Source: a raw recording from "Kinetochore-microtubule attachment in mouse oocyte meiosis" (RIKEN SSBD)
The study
The authors ask how the stability of kinetochore-microtubule attachments is regulated in space and time during meiosis I in mouse oocytes, including any roles of bivalent stretching, Aurora B/C kinase and kinetochore phosphorylation.

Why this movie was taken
It is one of several recordings of oocytes expressing an outer and an inner kinetochore marker together, made over different periods of meiosis, apparently to compare their positions; this purpose is inferred. Left: green is Hec1-mEGFP (outer kinetochore), magenta is tdTomato-CENP-C (inner kinetochore), as a maximum projection of 17 planes 1.5 µm apart. Right: transmitted light, middle plane only. The file name also contains "Nuf", which is unexplained. No drug treatment is stated. The folder name says the first 5 h of meiosis I, but the stage at the first frame is not recorded. There are 16 frames about 19.5 min apart, from 0 to 292.1 min; 4 are missing and black. Field 27 µm, 0.060 µm per pixel. The projection hides depth, and the long interval hides fast movements. Whole-field jumps are probably re-centring. Contrast is fixed per channel for this movie alone, so a weak channel can show mostly background; bleaching is uncorrected. Signal outside kinetochores is not explained in the record.

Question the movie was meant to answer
Where are the outer and inner kinetochore markers, and how do their distributions and relative positions change, if at all, over this period?

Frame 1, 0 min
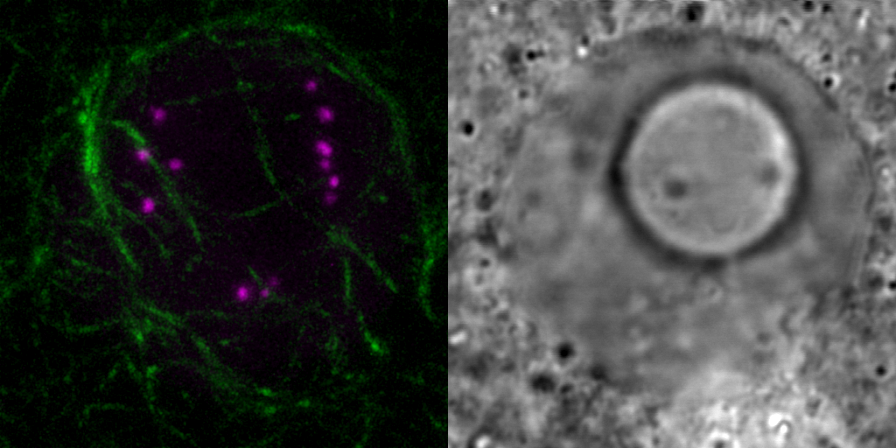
This is a mouse oocyte still at the germinal vesicle stage, with its nuclear envelope still a barrier. Transmitted light shows a large nucleus with a refractile nucleolus inside granular cytoplasm; its boundary is indistinct toward the lower side, but faint diffuse tdTomato-CENP-C fills the nucleus and stops abruptly all round, about 21 µm across, so unbound protein is being retained.

Each of the 20 bivalents pairs homologous chromosomes, whose kinetochores must attach to opposite spindle poles. CENP-C marks the inner kinetochore, on centromeric chromatin. Hec1, with its partner Nuf2, belongs to the outer Ndc80 complex, which grips microtubules and whose phosphorylation by Aurora kinases weakens attachment in other systems. The movie can show when and where the two markers come together, though not attachment stability itself.

At present they are apart. CENP-C forms about a dozen spots, mostly arranged around the nucleolus. That is fewer than 40 centromeres, probably through clustering, overlap or incomplete depth coverage. Hec1 shows no matching foci; it lies on filaments around the nucleus and in the cytoplasm, probably microtubules bound by expressed Hec1. Filaments that seem to cross the nucleus, including one over a CENP-C spot, may run along its surface, superimposed by projection. The simplest reading is that the envelope still keeps Hec1 from the centromeres.

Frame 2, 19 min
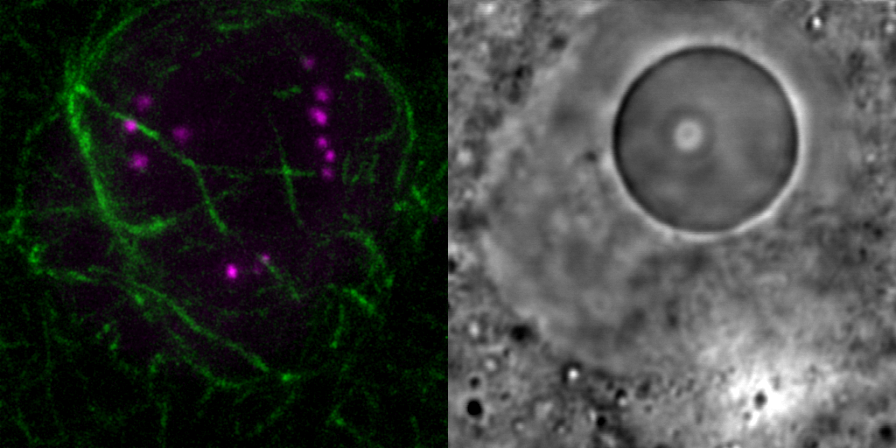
The oocyte's nuclear envelope is still intact. Diffuse tdTomato-CENP-C, now somewhat stronger, stays confined to the nucleus even though the changed focus, which also reverses the nucleolus's contrast, softens the nuclear boundary in transmitted light. CENP-C spots keep nearly the same arrangement, shifting together with the nucleolus; those in the row beside it hold their order. The cluster on the opposite side draws about 1-2 µm closer together in projection, which could be chromatin movement or slight rotation of the nucleus.

The Hec1-decorated filaments do reorganise: several thick bundles now meet at a bright point on the nuclear rim. This is probably a microtubule-organising centre gathering microtubules at the nuclear surface, though no centre is labelled here. One bundle passes over a CENP-C spot, but neighbouring spots still lack matching Hec1 foci, so this looks like superposition rather than recruitment. The persistent separation supports Hec1 remaining largely excluded from the centromeres by an envelope that is still a barrier.

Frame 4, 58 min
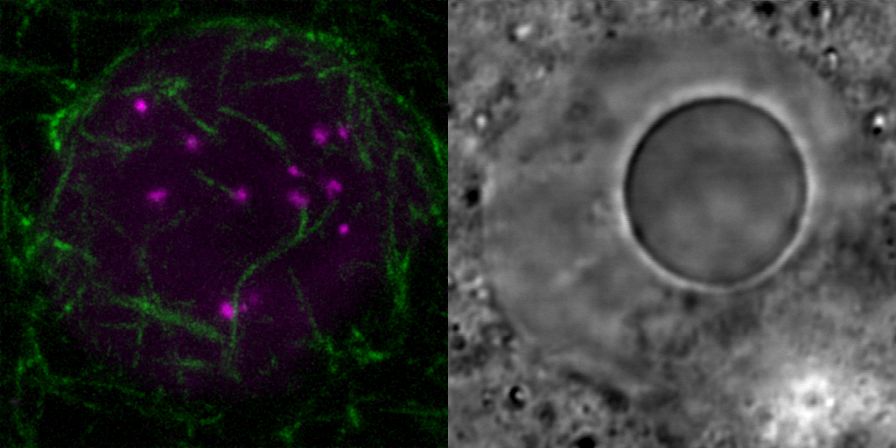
The oocyte's nuclear envelope is still a barrier at 58 min. Diffuse tdTomato-CENP-C fills a round, sharply bounded nucleus about 22 µm across, where breakdown would let it leak into the cytoplasm. The haze is stronger again than at 19 min, probably because newly made CENP-C is still being imported beyond what centromeres bind.

The CENP-C spots have rearranged: the row beside the nucleolus has become a looser group, the opposite cluster has spread, and one spot now overlies the nucleolus in projection. Chromatin movement or rotation of the nucleus could do this; the missing frame prevents tracking individual spots.

The thick Hec1-decorated bundles that met at the rim have given way to shorter, scattered filaments, with a bright patch remaining near the same place, so this perinuclear array is still being remodelled. A long filament passes close to some CENP-C spots, but no Hec1 foci match them, so outer kinetochore assembly is not yet evident.

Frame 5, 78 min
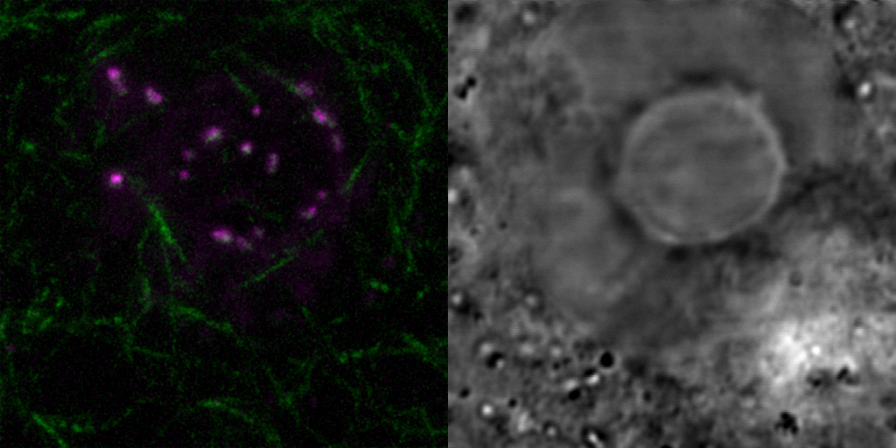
The oocyte has very probably begun nuclear envelope breakdown since 58 min. The diffuse CENP-C that filled a round, sharply bounded nucleus is now faint and irregular, while the surrounding cytoplasm has become slightly brighter, as if the unbound pool is escaping; what remains is partly a thin rim around the nucleolus, perhaps on perinucleolar chromatin. The nucleolus persists, slightly smaller with a weaker edge, which could be early disassembly or a focus change.

With the barrier failing, outer kinetochores start to assemble: Hec1 now coincides with most CENP-C spots, which it did not do before. Because this recurs at separate spots, away from filaments as well as near them, chance superposition is unlikely. Hec1 probably enters and binds inner-kinetochore platforms already in place. Endogenous Hec1 in mouse oocytes behaves the same way, lying outside the germinal vesicle and joining inner-kinetochore proteins only after breakdown [PMC3659288]. The markers overlap without a clear offset.

More CENP-C spots are resolved, about 20, several in elongated groups around the nucleolus, suggesting that clusters are loosening. Hec1-decorated filaments are sparser around the former nucleus, and no spindle is evident, so Hec1 loading appears to precede bipolar attachment.

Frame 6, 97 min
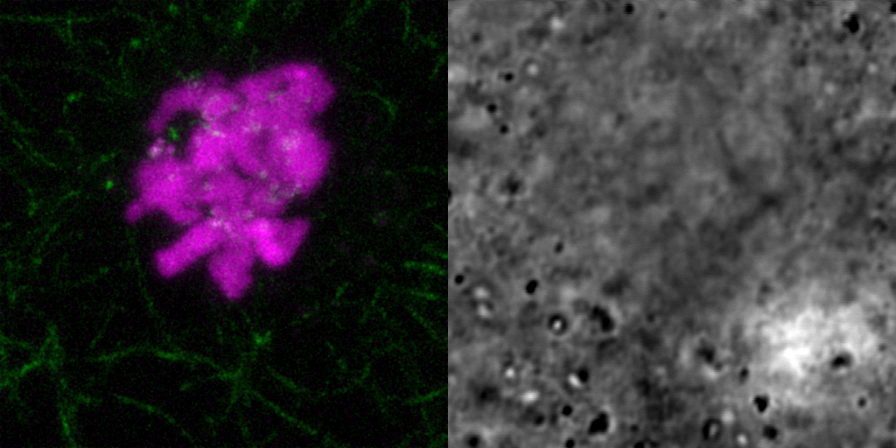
The oocyte has now entered meiosis proper: the nucleolus has gone, confirming nuclear envelope breakdown, and the bivalents have condensed and gathered into one mass about 14 by 11 µm, well inside the former 22 µm nucleus.

Whole chromosomes now carry intense signal in the CENP-C channel, so it outlines thick arms as well as centromeres. Sister oocytes show the same jump at whichever time their own nuclei break down, so it follows meiotic entry rather than a change in acquisition. Excess tdTomato-CENP-C, released into the cytoplasm, probably bound along the condensing chromosomes. A chromatin label missing from the record is less likely, because no chromatin was outlined while the nucleus was intact. The jump should not be read as kinetochore growth.

Hec1 remains as small foci on the chromosomes, several clustered at the inner ends of arms that splay outward. This fits kinetochores turned inward with arms outside, though projection limits that reading. Inner centromere spots are swamped, so their offset from Hec1 can't be judged. Hec1-decorated filaments persist in the cytoplasm, but no bipolar spindle is evident.

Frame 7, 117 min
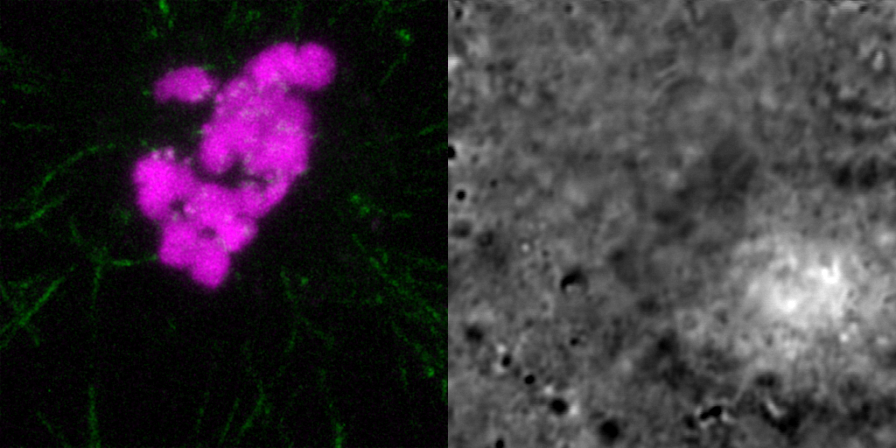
The oocyte's bivalents are still rearranging without a visible bipolar spindle. The arms that splayed outward at 97 min have become short, rounded lobes, probably through further condensation, though turning in depth would also foreshorten them. The mass has become longer and narrower, with an open gap on one side, and one bivalent now lies detached in projection. Microtubule forces could be spreading the chromosomes, but rotation could contribute.

Hec1 remains as small foci on the chromosomes. Several sit on the lobe edges facing the gap, where little bumps carry both Hec1 and tdTomato-CENP-C. These are probably centromeric ends, with the two markers overlapping and no resolvable offset; elsewhere the chromosome-wide signal hides inner kinetochores.

Cytoplasmic Hec1-decorated filaments now look straighter and many point roughly toward the chromosomes, one reaching their edge. This may be early microtubule organisation around chromatin, but it doesn't demonstrate kinetochore attachment.

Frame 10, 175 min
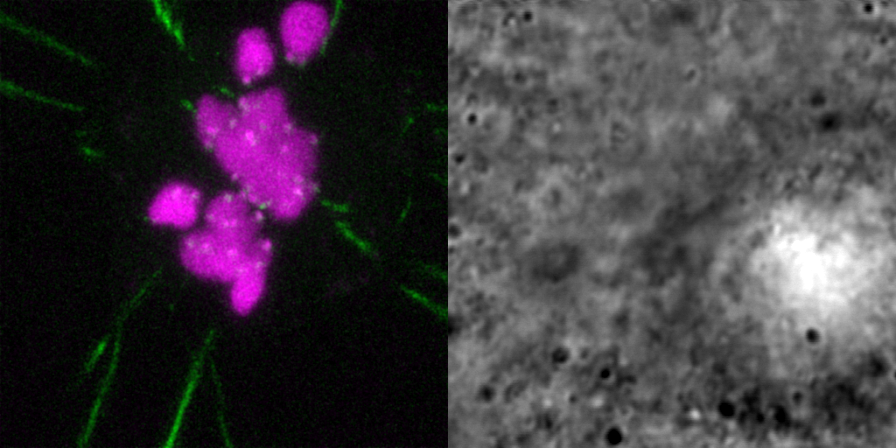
The oocyte's bivalents are spreading apart and resolving individually. The crowded mass has become a looser band at least 19 µm long, with at least three rounded bivalents now clear of it and a gap nearly dividing the rest. Microtubule forces probably drive this. In other mouse oocytes, chromosomes move along the spherical young spindle to the rim of its future equator, forming a prometaphase belt [PMC12457643], and this band could be one seen edge-on, though the projection can't confirm it.

Kinetochores are now clearer: discrete CENP-C spots stand out above a somewhat dimmer chromosome-wide signal, many capped or overlapped by Hec1, and several protrude from chromosome edges, as centromeres under pull might. Where the two can be paired, Hec1 lies mostly within about 0.2 µm of CENP-C and in no consistent direction relative to the chromosome, so a real inner-outer offset remains uncertain.

Hec1-decorated filaments have become fewer, straighter and roughly radial, mostly leaving a clear zone around the chromosomes. Within that zone a faint Hec1 haze is brighter than at 117 min and fades several micrometres out. A young spindle that Hec1 marks only weakly probably occupies it, although no pole is visible.

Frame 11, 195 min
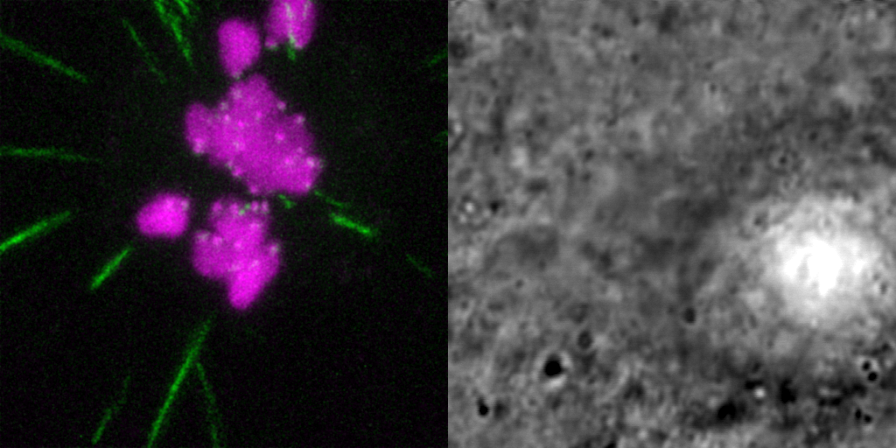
The oocyte's bivalents keep the same broad arrangement, as expected in prometaphase, but continue to spread slowly. The two main groups, nearly bridged at 175 min, now have a clear gap of roughly half a micrometre between them, and the detached bivalent beside them has edged outward. About two hours after envelope breakdown is too early for normal anaphase in mouse oocytes, so this is probably chromosome repositioning, or tilting of the band, rather than homologue separation.

Centromeres protrude more distinctly. About five kinetochores line the lower group's edge facing the gap, and others stud both long sides of the larger group. Forces on kinetochores could cause this, though rotation could bring them into profile. Many carry overlapping Hec1 and CENP-C. Two Hec1-rich spots in the row lie slightly apart from the neighbouring CENP-C spots, but could be filament fragments, so a consistent outer-inner offset is still unproven.

Hec1-decorated filaments remain radial, several thicker than before. One crosses an outlying bivalent in projection, which doesn't establish attachment.

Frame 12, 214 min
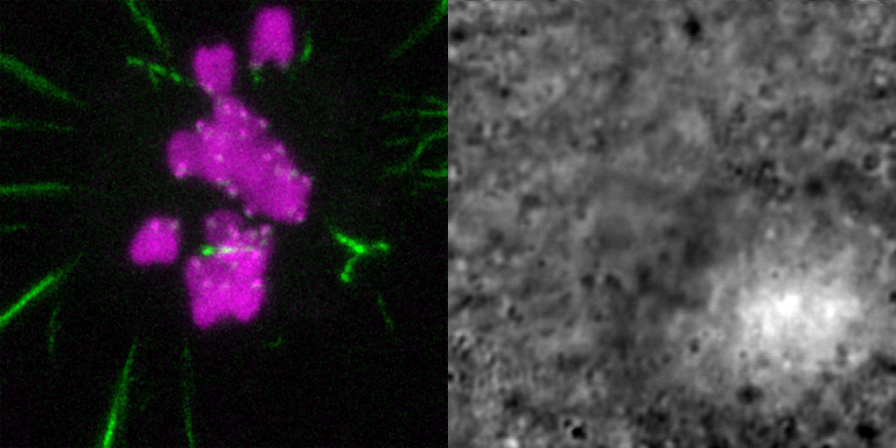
The oocyte's bivalents are still being repositioned, now with some sign of ordering. The larger group has become narrower and straighter, with CENP-C/Hec1 kinetochores studding both long sides and fewer over its middle. Homologous centromeres drawn toward opposite poles would produce this, but rotation could too, and the sides can't be paired into individual bivalents. The differently arranged lower group and outlying bivalents argue against a completed metaphase plate.

The lower group rearranges most: its pointed end becomes two lobes, and the kinetochore row facing the gap breaks up around a rounded bivalent. The gap persists without clear widening, which doesn't suggest progressive homologue separation.

A bright Hec1 streak now crosses that group and extends beyond it without matching CENP-C foci, so it is probably a filament rather than a kinetochore. This strengthens the filament-fragment reading of the two earlier Hec1-rich spots, which are no longer there. Elsewhere the markers largely overlap; Hec1 sits slightly outside CENP-C at a few edge kinetochores, but not consistently.

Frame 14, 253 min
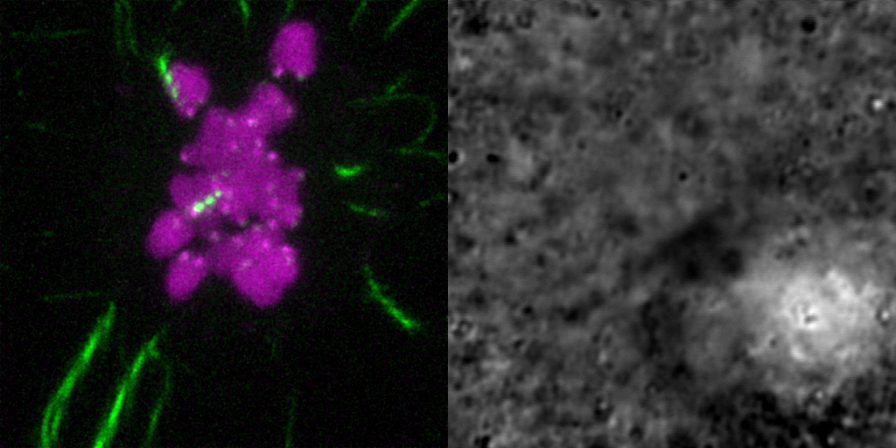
The oocyte's bivalents have regrouped: the two groups now overlap as one irregular mass about 13 µm long, with only small holes where the gap was. The gap's closing argues against homologues separating across it. Prometaphase repositioning or a tilting belt could each close it in projection, and the missing frame hides the path.

Kinetochores now lie across the face of the mass as well as along its edges, so the two-sided order I saw at 214 min was probably a matter of viewing angle, not lasting alignment. Two outlying bivalents carry paired CENP-C spots on the end facing the mass, with arms outward. That suits a prometaphase belt, although two bivalents can't establish it.

Three bright Hec1 beads in a line cross the mass without a matching CENP-C row, and another beaded strand runs along an outlying bivalent; both are probably filaments. At kinetochores the markers still overlap without a consistent offset. Cytoplasmic Hec1-decorated filaments have thickened into long bundles on one side.

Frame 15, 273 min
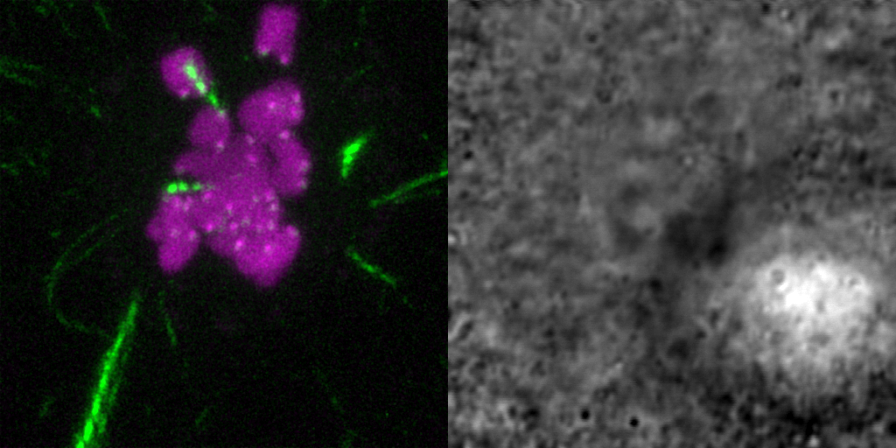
The oocyte is still in prometaphase-like rearrangement: its bivalents shift against one another without separating into two sets or forming a clear metaphase plate. The lower holes in the mass have nearly closed, while a cleft now sets off a bivalent on one flank. Microtubule-driven repositioning probably contributes, but tilting of the whole group would also change these overlaps.

One outlying bivalent still points its paired CENP-C spots toward the mass, as a belt would predict. Several kinetochores on one flank instead face outward, as expected for centromeres directed toward a pole, so the geometry remains ambiguous.

CENP-C and Hec1 overlap or lie side by side at many small foci, especially in the lower mass, with no consistent direction of offset. The bright Hec1 bead row has moved into a notch at the mass's edge without a matching CENP-C row. The other strand now spans from an outlying bivalent to its neighbour, where its tip lies about 0.25 µm from a CENP-C spot. Both still look like filaments; the tip could have met a kinetochore or merely crossed it in projection, so attachment is not shown.

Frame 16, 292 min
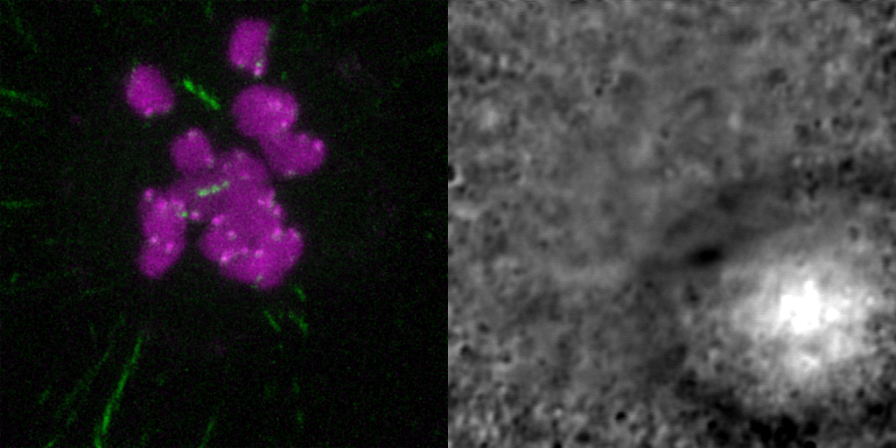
The oocyte ends the recording still in a prometaphase-like state, roughly 3.6-3.9 h after envelope breakdown: its bivalents loosen again rather than align or separate into two sets. A gap now partly separates the left-flank bivalent, a cleft sets off the upper-right pair, and one outlying bivalent has moved about 2 µm away from the others. Unequal displacements suggest individual repositioning, probably by microtubules, though tilt may contribute.

The Hec1-decorated filaments decline sharply: they cover less than half the cytoplasmic area they did at 273 min, and the thick bundles have thinned. Kinetochore foci remain about as numerous, so the filament pool is shrinking, or moving out of the imaged depth, independently of kinetochore Hec1. The strand that overlay the outlying bivalent is still in place while the bivalent has moved off it, so it is a filament and the earlier overlap was superposition or, at most, a transient contact. A small bivalent keeps CENP-C at opposite ends, 1.6 µm apart at 273 min and 1.9 µm now, consistent with opposed homologous centromeres; so small a projected change doesn't show stretching.

At kinetochores, Hec1 and CENP-C still largely overlap. At the uppermost bivalent a second Hec1 focus lies on the chromosome side of CENP-C, but a faint Hec1 filament runs up to it, so it needn't be kinetochore Hec1. The movie doesn't establish a consistent outer-inner offset.

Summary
In meiosis I, kinetochores must link each bivalent's homologous centromeres to opposite spindle poles. From 0 to 58 min the oocyte kept its nucleus, which retained diffuse CENP-C throughout. CENP-C already marked centromeres around the nucleolus, while Hec1 lay on filaments, probably microtubules, without matching centromeric foci.

By 78 min the diffuse pool had largely dispersed, so envelope breakdown had probably begun, and Hec1 coincided with most CENP-C spots. By 97 min the nucleolus was gone and condensed bivalents had gathered into one mass, with intense chromosome-wide signal in the CENP-C channel.

The bivalents then loosened into a band at least 19 µm long by 175 min, formed separate groups at 195-214 min, regrouped by 253 min and loosened again by 292 min. Microtubule forces probably moved them, though tilt may contribute. Hec1-decorated filaments became roughly radial, mostly outside the chromosome region, and declined sharply at 292 min; a faint Hec1 haze around the chromosomes probably marks a young spindle. The oocyte ended in a prometaphase-like state, without a clear metaphase plate or anaphase. Its bivalents stayed more crowded than in three sister oocytes, one of which had lined up parallel, stretched bivalents by the end. Neither attachment nor its stability was measured.

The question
The movie answers partly. Change in distribution is its clearest result: CENP-C is at centromeres from 0 min, whereas Hec1 matches these spots only by 78 min, between frames showing an intact nucleus (58 min) and a lost nucleolus (97 min). Hec1 then persists as small kinetochore foci to 292 min, besides its filament pool.

Relative position within the kinetochore remains unresolved. From 175 min paired foci lie about 0.2 µm apart on average. Part of this is a shift of about 0.1 µm in the same direction in every recording examined, probably channel misregistration; after removing it, no outward displacement of Hec1 is detectable. The apparent reversal at 292 min lies at a filament's end. Projection, filament overlap and the chromosome-wide signal hide any fine offset, so neither a stable separation nor a progressive change is shown.

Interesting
1. Hec1 loading coincides with envelope breakdown, as reported for endogenous Hec1 in mouse oocytes [PMC3659288]. Nuclear exclusion could delay outer kinetochore assembly, but cell-cycle kinase activation could also trigger it. The timing is fairly secure to within one interval; the cause is not. Image every minute with an independent envelope marker, and target Hec1 to the nucleus before breakdown.

2. Hec1-decorated filaments shift from a perinuclear network to radial bundles around a chromosome-containing clear zone, then decline. In three sister oocytes they nearly vanish by 292 min while kinetochore foci remain. This could reflect microtubule reorganisation into the spindle, or assemblies formed by excess Hec1. The rearrangement is clear, the filaments' identity only probable. Co-label tubulin, depolymerise microtubules, lower expression and test endogenously tagged Hec1.

3. Signal in the CENP-C channel spreads over whole chromosomes by 97 min and then fades by about 40% from 117 to 292 min in displayed brightness. Three sister oocytes show the same jump at their own breakdown, whatever its clock time, so changed acquisition is unlikely. Excess CENP-C might bind condensed chromatin once centromeric sites are filled; a chromatin label missing from the record is less likely, as chromatin was not outlined before breakdown. The fading could be bleaching or unbinding. Check the constructs, titrate expression, and stain endogenous CENP-C.

